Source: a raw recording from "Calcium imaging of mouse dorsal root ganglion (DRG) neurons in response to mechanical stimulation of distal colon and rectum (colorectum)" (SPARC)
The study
The authors remove mouse colorectum, spinal nerves and attached dorsal root ganglia (DRG, clusters of sensory neuron cell bodies), keep them in warm Krebs solution, and image ganglia while stimulating the colorectum mechanically, then chemically, to characterise and locate its sensory neurons.

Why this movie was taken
It is one of many recordings across spinal levels, mice and stimuli, not chosen for its content. It shows the S1 DRG of a 21.7-week female, zymosan group; VGLUT2 neurons express GCaMP6f (brighter when calcium rises). From the file name, the stimulus is probably graded colorectal distension (15 to 60 mmHg); onset times are not recorded. Only a small share of neurons serve the colon. Top: widefield fluorescence, reduced in size. Bottom: same field, aligned, each spot's rise over baseline relative to its surroundings (black none, white 4%), lightly smoothed; it hides field-wide changes, and movement, focus shifts or debris can light it up; rings or crescents are probably dust. 175 frames, 0 to 34.8 s, one kept in 12, so brief events can be missed. Scale unknown; the record's pixel size and frame rate do not fit this file.

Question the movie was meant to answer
Do any neurons in this ganglion change calcium during the recording, and if so where and when?

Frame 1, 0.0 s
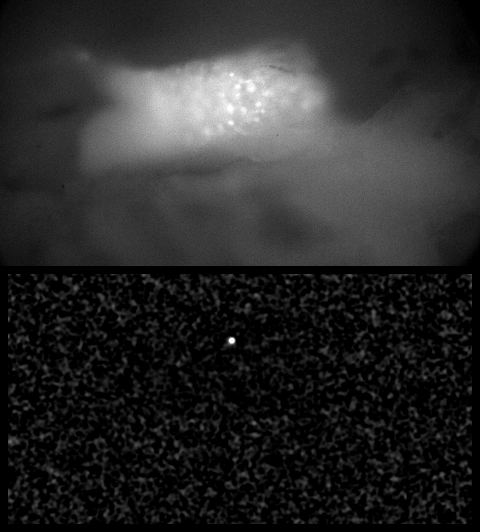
The S1 dorsal root ganglion holds the cell bodies of sensory neurons, each with one axon that splits into a peripheral branch, here still attached to colorectum in some cells, and a central branch toward the spinal cord. When distension opens mechanically gated channels in a colonic ending, spikes travel along the axon; if they invade the soma, voltage-gated channels admit calcium and GCaMP6f in the VGLUT2 neurons brightens. The signal therefore reports firing indirectly, and its decay reflects calcium clearance and indicator kinetics. The test is which few somata respond to probable colorectal stretch.

The ganglion lies as a bright body tapering into nerve or root at one end, with a cluster of round, sharply resolved somata toward the other. Their steady glow reflects indicator expression, resting calcium and focus, so a bright soma is not necessarily an active one. Deeper neurons probably merge into the haze.

One neuron already stands out: a compact spot in the change map coincides with a small soma at the cluster's margin, its calcium above its own baseline while its neighbours stay at noise level. A single round spot argues against whole-tissue movement. Whether it fires spontaneously or already answers a stimulus cannot be told, since onset is unrecorded.

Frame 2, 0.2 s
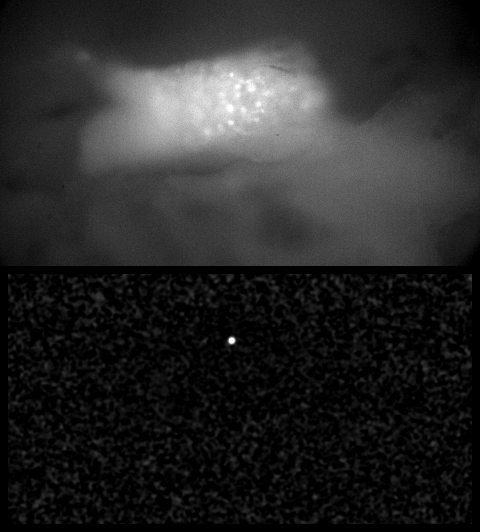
The same single neuron at the cluster's margin still holds its calcium above baseline 0.2 s later, and no other soma has joined it. Its spot persists in the same place and at about the same size, so the first frame was not a one-frame flicker. That persistence does not yet mean continued firing: in DRG somata GCaMP6f usually needs 1 to 2 s to return to baseline after a single spike (PMC6513768), so either the tail of an earlier burst or ongoing spikes would look like this. The spot is at the top of the map's 4% scale, so a modest rise or fall would be hidden there; in the fluorescence itself the soma stands about 13% above its later baseline, and probably more without the surrounding haze.

The neighbouring somata stay at noise level, and the faint grain around them merely weakens across the whole field, which is not neuronal. So far activity is confined to one cell, with no sign of a shared response to distension.

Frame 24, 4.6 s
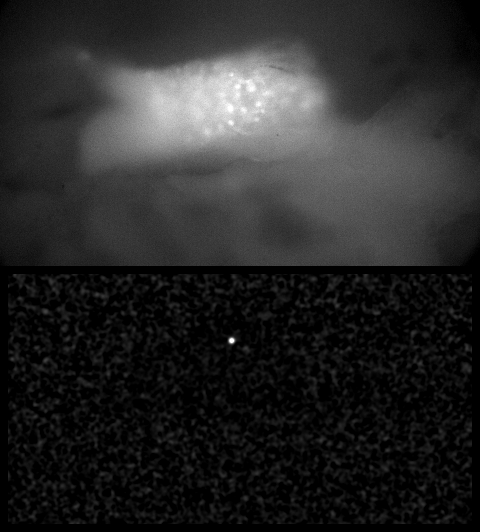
The single neuron at the cluster's margin is firing again rather than only clearing an old load: its calcium rises afresh during this interval. In the fluorescence its excess dips to about 9 to 10% at 1.0 s, climbs to about 16% by 1.8 s, holds near 13% to 3.0 s, then sags to about 7 to 9% by 4.2 to 4.6 s. The map's centre is saturated, so there this shows only as a spot that shrinks, widens and shrinks again. Neighbouring somata do not change in step, so focus or movement is an unlikely cause.

A rise needs new calcium, most simply from further spikes. The fading tail of one spike cannot explain it, since in DRG somata such transients usually end within 1 to 2 s and closely spaced ones sum into a raised level (PMC6513768). Mitochondria can add a shoulder or plateau to a large load (PMC3481352) and may slow the sag, but are a less likely source of so quick a step.

No other soma rises above noise. If distension has begun, it has recruited no further visible neuron, and this cell's activity may be spontaneous.

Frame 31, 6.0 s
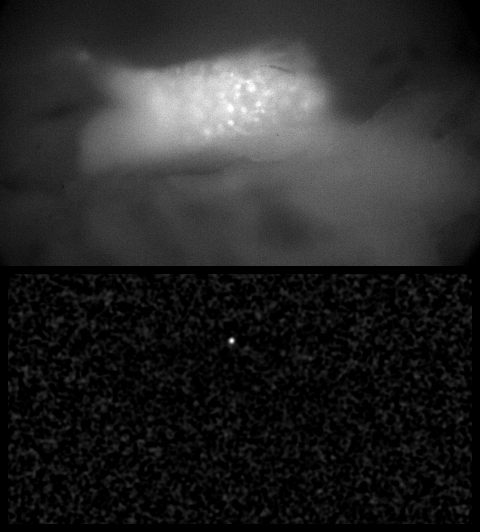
The active neuron at the cluster's margin fires once more and then begins to lose its excess calcium. Between 4.2 and 4.8 s its signal steps back up from about 7 to 9% to about 12%, and the spot in the map widens with it; neighbouring somata show no such step, so this is best read as at least one further spike or short burst. From 5.0 s the excess falls, to about 6% by 6.0 s, and the spot shrinks and softens while its centre remains near the top of the scale. Neighbouring somata stay as sharp in the fluorescence view, so a focus shift is a less likely cause of the fall.

The decline probably follows the soma's own calcium as removal outpaces entry. In other DRG neurons the plasma-membrane calcium pump does most of the extrusion, helped by uptake into endoplasmic reticulum (PMC3481352). Entry may have stopped after this last step, or spikes may be arriving less often.

No other neuron rises above noise, so there is still no sign that distension has recruited a colonic population.

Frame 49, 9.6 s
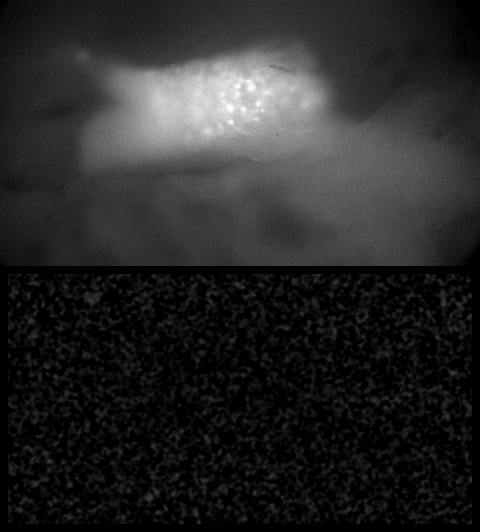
The neuron at the cluster's margin has now cleared nearly all its excess calcium. Its signal drops below the top of the map's scale by 6.2 to 6.6 s, fades to a faint trace by 8.4 s, and is all but lost at 9.6 s, when about 1.5% remains in the fluorescence. Entry has therefore probably stopped or become very sparse, leaving pumps and intracellular stores to finish clearance; a slight hump near 9.2 s is too close to noise to count as another spike.

Since about 5 s the fall has been close to exponential, with a time constant of about 2 s. At that rate the excess present at the start would have largely gone by 5 s, so the earlier hold was not one long tail. The renewed rises at 1.8 and 4.8 s explain it more simply: repeated firing kept topping up the soma until about 5 s. Mitochondrial release may have added to the hold but is not needed to explain it.

No other soma has risen. A faint patch at the end lies beyond the ganglion's edge and is not a soma. The ganglion is now nearly quiet, with no visible recruitment by distension.

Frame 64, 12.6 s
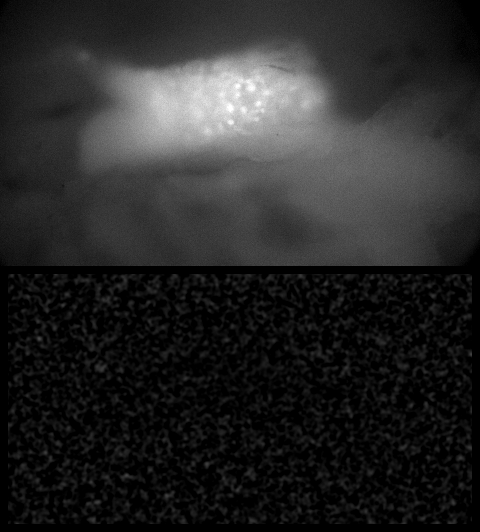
The ganglion is quiet: the neuron at the cluster's margin reaches its baseline at about 10 s, stays within about half a percent of it on average, and no other soma rises above noise. Its calcium does not rebound, so its earlier activity looks like a discrete bout that has ended rather than regular ongoing firing with gaps shorter than this. Even a single spike in it should have shown, because in DRG somata one spike usually adds more than 3% and takes 1 to 2 s to fade (PMC6513768), spanning several kept frames; in dimmer or deeper cells, haze could reduce such a rise below the noise.

The faint patch outside the ganglion flickers and fades by about 11 s, and the dim speck in the last frame is barely above the grain and lies away from the sharp somata, so neither counts as a neuronal response. The somata keep their steady glow and sharpness, so loss of focus is unlikely to be hiding activity in this layer. Either distension has not started, or it drives no cell visible here; deeper neurons remain untested.

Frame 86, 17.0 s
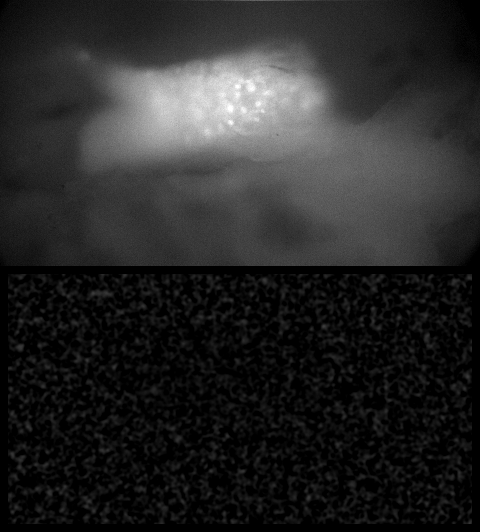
The ganglion remains silent: the neuron at the cluster's margin stays at baseline and no other soma gives a clear response. Its quiet period, counted from about 10 s, is now longer than the fall that preceded it, which favours a single bout of firing over a short repeating cycle. A faint speck beside a bright soma around 13 to 15 s, under 1% in the map, follows the tissue's slight sway, so it is probably movement rather than calcium. Resting calcium and focus appear unchanged in this layer.

The other feature above the grain is a faint patch beyond the ganglion's edge, near its tapering end. It jumps between neighbouring spots in a narrow strip where no cell body is visible, one spot dimming as another brightens. That is what a loosely held strand of tissue or debris would do as it sways, and not what a fixed axon or soma would do when it fires.

One caution: the true frame rate is uncertain, so comparisons of the decay with GCaMP6f kinetics hold only if the labelled seconds are real time. The finding of one active cell does not depend on this.

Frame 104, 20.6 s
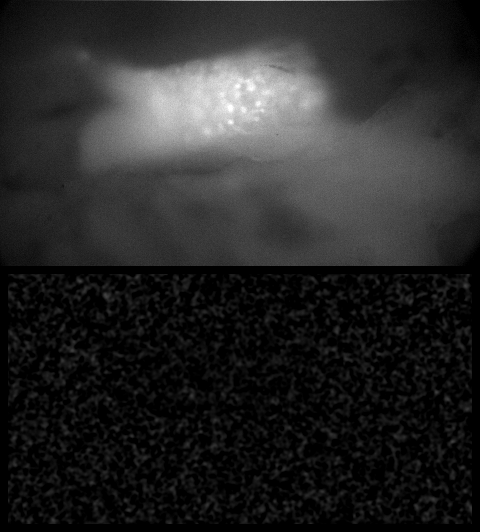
The ganglion stays silent for another 3.6 s: the neuron at the cluster's margin holds at baseline and no other soma clearly rises above noise. That cell has now been quiet for about 11 s, slightly longer than the whole visible part of its earlier activity. If it is colonic and the colorectum were still stretched, it would have to have adapted completely; if it was firing spontaneously, its bouts are widely spaced. The frames cannot choose between these.

Silence elsewhere need not mean the colorectum is unstimulated. In earlier work with this kind of preparation, nearly half of the S1 colorectal afferents recorded responded only to noxious distension and about a fifth were mucosal, answering luminal flow rather than stretch; only about 3% of VGLUT2 neurons innervate the colorectum at all (PMC6513768).

The faint patch beyond the ganglion's edge, near its tapering end, returns around 17.8 to 18.8 s and weakens within a second. It lies in the same narrow cell-free strip as before, so loosely held material swaying in the bath remains the likelier source.

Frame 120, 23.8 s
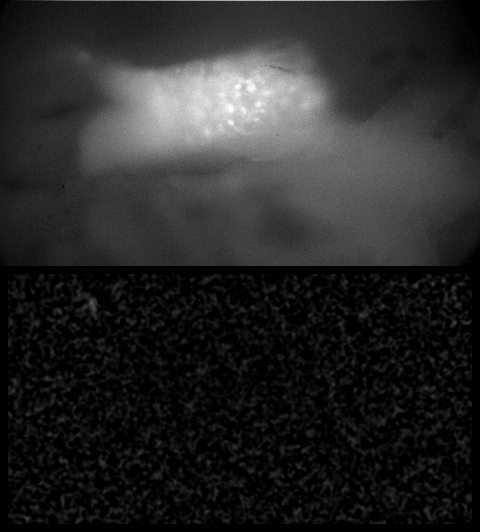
The ganglion gives no clear delayed response: the cell at the cluster's margin has now held at baseline for about 14 s, and the sharp somata keep their steady glow. Two weak flickers appear on the side of the ganglion across the cluster from that cell. At 20.6 to 20.8 s a soma-sized spot brightens by about 0.7%, and at 23.2 to 23.4 s a slightly larger patch beside it reaches a similar level. Either could be a few spikes in a neuron dimmed by overlying tissue, but both last well under a second and sit close to the noise, so I would not count them.

The stronger change is again beyond the ganglion's edge near its tapering end, where a patch comes and goes, shifts and is strongest and elongated at 23.8 s. Spikes in an axon would be expected to brighten a fixed stretch of nerve, whereas this patch brightens in one spot as it dims in the next, and no soma is visible there. Loose connective tissue or debris caught near the nerve or root, swaying in the bath, is the best guess, though the frames do not prove it.

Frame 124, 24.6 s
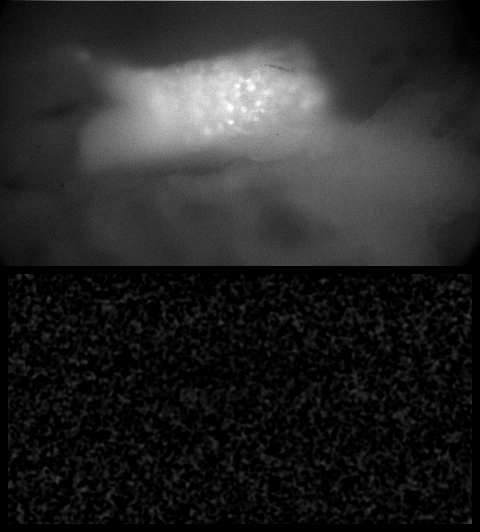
The ganglion shows no clear new calcium response: the earlier neuron does not visibly fire again, and no soma makes a compact rise like the one that opened the recording. Along the edge of the soma cluster, a weak, diffuse patch is just visible through the grain from about 24.0 s and again at 24.6 s. If real, it could be the start of a small calcium rise, perhaps in a neuron below the focal plane whose light is scattered by the tissue above. It stays so close to noise, without growing steadily, that I would not count it as activity unless it strengthens or persists in one place.

The patch beyond the ganglion's tapering end fades and changes shape within less than a second, which still fits swaying tissue or debris better than firing in an axon.

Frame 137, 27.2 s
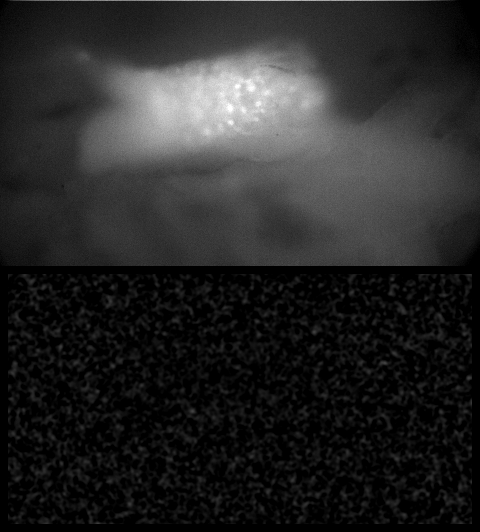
The ganglion's sharply resolved neurons remain at baseline, and the neuron that opened the recording has shown no second bout for about 17 s, so the episode still looks isolated, whether spontaneous or evoked. The weak patch at the edge of the soma cluster, across from that neuron, is lost in the grain at 24.8 to 25.0 s but flickers back between about 25.2 and 27.2 s at nearly the same place, ending as a small speck. It adds up to only about half a percent, far below the opening neuron's signal, so it is neither a clear calcium response nor easily dismissed as random grain. A deep neuron firing sparsely, or slight movement at the tissue edge, could each produce it.

Beyond the tapering end, the other patch returns at 25.0 s, weakens, returns at about 26.4 s, and is fading by 27.2 s. This repeated waxing and waning in a cell-free area fits loosely held tissue or debris swaying, although the cause is unproven. Nothing here shows distension clearly recruiting more neurons.

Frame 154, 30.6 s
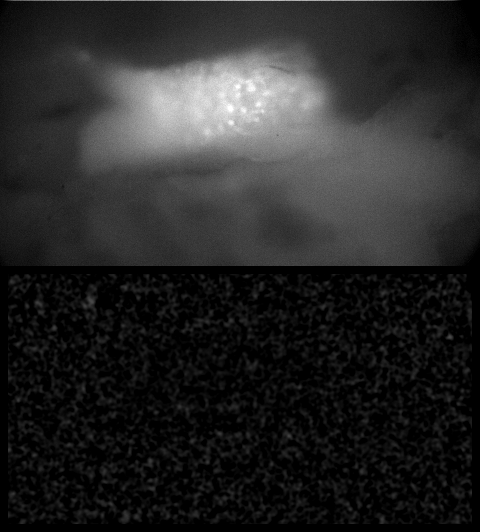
The ganglion's sharply resolved somata show no clear response, but the weak patch at the soma cluster's edge, across from the opening neuron, now builds at one position. It wavers from 27.4 s, peaks at about 1% between 29.6 and 30.2 s, and is almost lost by 30.6 s. Random grain would be unlikely to return so persistently to one place, and the ganglion's small overall shifts explain little of it. A neuron below the focal plane, firing a few spikes whose light is scattered by overlying tissue, could produce this, but so could local movement of a bright tissue edge, and the patch does not coincide with a sharp soma. Its weak, slowly wavering rise, far below the opening neuron's signal, does not establish a newly recruited cell.

Beyond the tapering end, the other patch waxes and wanes as before, changing from compact at 28.8 s to elongated at 30.6 s at the opposite end of its strip, which still fits swaying loose tissue or debris. Any distension is producing no coordinated response among the visible neurons.

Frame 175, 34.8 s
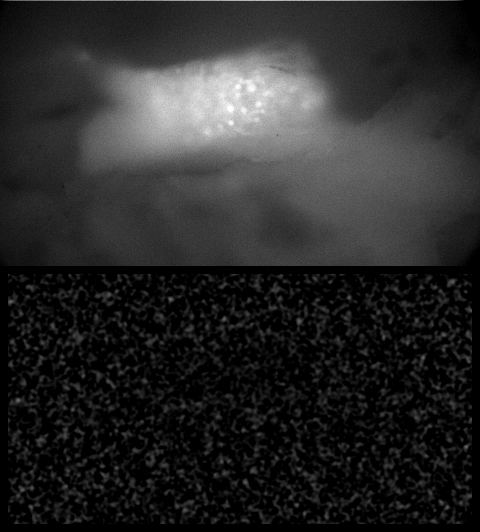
The ganglion ends the recording quiet: no visible soma rises above noise, and the neuron at the cluster's margin has stayed at baseline for about 25 s. The weak patch on the far side of the cluster sinks back after 30.6 s, with at most a faint flicker near 33 s, so it gives little support for a deeper neuron being recruited. The patch beyond the tapering end shows faintly between about 31.8 and 32.8 s, then is lost. The grain strengthens over the whole field, including cell-free areas, at 34.8 s, probably because smoothing has fewer frames to average at the end, so it is not a late calcium rise.

The movie's answer is therefore one clearly active neuron, already elevated at the start, driven up again by about 1.8 and 4.8 s, and recovered by about 10 s: a bout of repeated firing that then stopped. Because the bout began before the recording and no stimulus times are known, spontaneous firing and a response to distension remain equally open from these frames. Steady tonic firing, which would be absorbed into a cell's baseline, and small responses in deep neurons are not excluded.

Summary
Each neuron in this S1 ganglion links a peripheral target, in some cells the colorectum, to the spinal cord. Spikes that invade the soma admit calcium and brighten GCaMP6f, so the movie reports firing indirectly, and only in VGLUT2 neurons near focus.

One small soma at the cluster's margin already has raised calcium at 0.0 s, about 12% over its later baseline. It dips, rises again to about 16% at 1.8 s, sags, and steps up once more at 4.8 s, so it is firing repeatedly. From 5 s the excess decays with a time constant near 2 s, is 6% at 6.0 s, and is gone by about 10 s as pumps and stores clear the load. It stays quiet to 34.8 s.

No neighbour clearly responds. A weak patch across the cluster from this soma reaches about 1% near 29.8 s; it may be a deep neuron or moving tissue. The changes beyond the tapering end alternate between nearby spots and recur in the ganglion's other recordings, so they are probably loosely held tissue or debris.

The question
Yes: one neuron, at the cluster's margin, changes calcium. The frames at 0.0 and 6.0 s show its compact signal matching a soma, and those at 17.0 and 34.8 s show it at baseline. Where is clear; when only partly, because the bout began before the recording and the map's scale hides the peaks, though fluorescence shows the renewed rises by 1.8 and 4.8 s. This movie cannot say whether distension caused them. Companion recordings argue against assuming so: at the same position a soma fires repeated bouts in another recording named for distension and in one named for mucosal flow, yet is silent in a second flow recording. Spontaneous bouts fit this simply; sensitivity to both stimuli is possible, though no such afferents were found in S1 earlier (PMC6513768). Steady tonic firing, field-wide changes and deep neurons could be missed.

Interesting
1. The active neuron's long hold is made of separate upward steps, each followed by a decline over seconds. In the other distension recording, isolated steps at the same position decline similarly. I am fairly sure this is repeated firing, less sure of spike numbers, and unsure of the seconds: at the 100 frames per second used earlier (PMC6513768), all times would shrink to about 0.6 of those labelled. Full-rate traces with simultaneous axon recording would count the spikes.

2. The active soma is distinct in the fluorescence view at 0.0 s but blends into the haze by 17.0 s. Its resting signal is therefore probably low, so equally dim silent neurons may be overlooked when choosing cells. Moderately sure; a high-potassium challenge at the end would reveal them.

3. Neighbouring somata stay silent during its activity. In other work, colonic inflammation greatly increases gap-junction coupling between satellite glia and, in about 12% of neurons, between neurons (PMC4602093). No spread is visible here, though one cell is weak evidence. Stimulating single somata in zymosan and control ganglia, with and without gap-junction blockers, would test it.

